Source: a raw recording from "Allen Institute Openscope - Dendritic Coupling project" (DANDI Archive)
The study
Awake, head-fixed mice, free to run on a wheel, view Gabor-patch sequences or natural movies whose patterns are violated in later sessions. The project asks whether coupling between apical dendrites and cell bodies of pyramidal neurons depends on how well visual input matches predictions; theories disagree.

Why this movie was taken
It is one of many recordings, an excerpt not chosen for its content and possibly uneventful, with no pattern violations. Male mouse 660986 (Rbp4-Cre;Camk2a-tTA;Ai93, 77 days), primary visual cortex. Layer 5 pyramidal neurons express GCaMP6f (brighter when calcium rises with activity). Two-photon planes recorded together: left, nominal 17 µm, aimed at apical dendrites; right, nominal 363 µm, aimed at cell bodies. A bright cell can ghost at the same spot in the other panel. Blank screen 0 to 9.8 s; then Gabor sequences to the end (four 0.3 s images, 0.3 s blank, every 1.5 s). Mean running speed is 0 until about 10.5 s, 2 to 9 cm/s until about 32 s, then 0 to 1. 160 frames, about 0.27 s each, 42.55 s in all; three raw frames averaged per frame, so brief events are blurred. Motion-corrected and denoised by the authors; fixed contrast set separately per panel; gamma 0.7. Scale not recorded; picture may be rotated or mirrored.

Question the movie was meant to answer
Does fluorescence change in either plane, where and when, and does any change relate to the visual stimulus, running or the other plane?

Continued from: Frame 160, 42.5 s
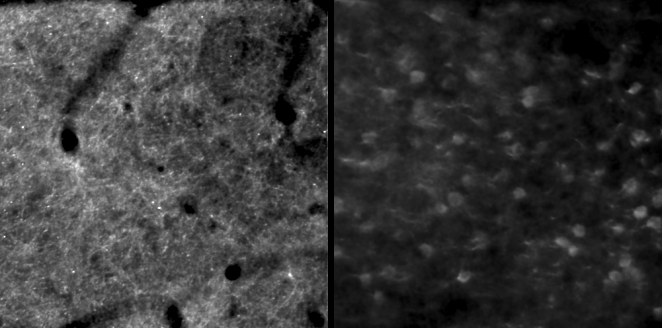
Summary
Layer 5 pyramidal neurons integrate feedforward input near the soma with feedback on apical tufts; back-propagating and dendritic spikes can link the two, and GCaMP6f reports the resulting calcium. At rest before a blank screen, activity was sparse: single somata flared at 1.1, 2.7, 4.5 and 6.4 s, and a few tuft branches at 0.8, 4.0 and 8.8–9.1 s. At 10.2 s, as Gabors and running began close together, diffuse neuropil signal rose in both planes, followed by whole tuft branches and several somata. Tufts peaked near 11.0–11.2 s, collapsed by 11.8 s, and fired again around 12.3 s, with the central fork and lower-right dendrite re-recruited. Through the run, different branches took brief turns (for example 16.3, 21.4, 26.0, 27.3 and 30.5 s), while a few somata, notably the middle and lower-right cells, stayed loaded with calcium or burst repeatedly. After running ended near 32 s, activity thinned but persisted, with tuft events at 37.5 and 40.4 s. By 42.5 s most bright somata were near their initial level.

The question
Largely answered for change and stimulus, not for coupling. Fluorescence changes in both planes: connected branches in the tufts (11.0, 12.3, 30.5, 40.4 s), individual somata (11.0, 17.1, 29.7 s), and diffuse neuropil. The neuropil of both planes cycles with the 1.5 s sequences, lowest around the first image and highest about 0.75–1.0 s after onset, near the third and early fourth. It does so during running and again at rest, not before the Gabors, and scales with local labelling, so a visual response is more likely than stray light. This rhythm was weak or absent in three other recordings, so it may not generalise. During the run, branch activity was about three to four times higher in the fourth image and blank than earlier in the sequence, with exceptions (16.3, 19.3, 28.4 s); at rest events were too few to tell. Neuropil, branches and somata were all more active during running than afterwards, but running and Gabors begin within a second and adaptation may contribute, so running's share is unknown. Events before Gabors and at 37.5–40.4 s show that individual events require neither. Planes sometimes rise together (10.7, 37.5 s) and often diverge (11.8, 12.8, 30.8 s). One tuft process lit shortly before both blank-screen bursts of the middle-region soma (0.8 and 4.0 s), which is suggestive only; no branch was traced to a soma, and ghosts mimic correspondence, so coupling remains unresolved.

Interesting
1. A few somata remain bright for seconds while their neighbours stay dim (middle and lower-right cells, 13.6–17.1 s). This could mean sustained firing in a strongly running-modulated subset, or unusual calcium buffering. The persistence is clear, the cause uncertain. Targeted electrical recording, across many runs with and without stimuli, would test it.

2. Tuft branches lose calcium together within about half a second while somata decay more slowly (11.2–11.8 s). Faster dendritic clearance, known in other V1 layer 5 neurons [PMC6974354], or continued somatic firing could explain this. I am confident of the difference for these events, not the mechanism. Sparse labelling with fast imaging of one cell's soma and tuft would separate them.

3. The fine structure of both planes shifts from its resting pattern at about 10.2–11 s and stays shifted through the run (11.8, 17.1 s). Afterwards the deep plane largely returns, the tuft plane only partly by 42.5 s. Running may displace the cortex in depth, changing which dendrites are sampled. I am moderately sure; a calcium-insensitive structural marker and volumetric imaging would test it.

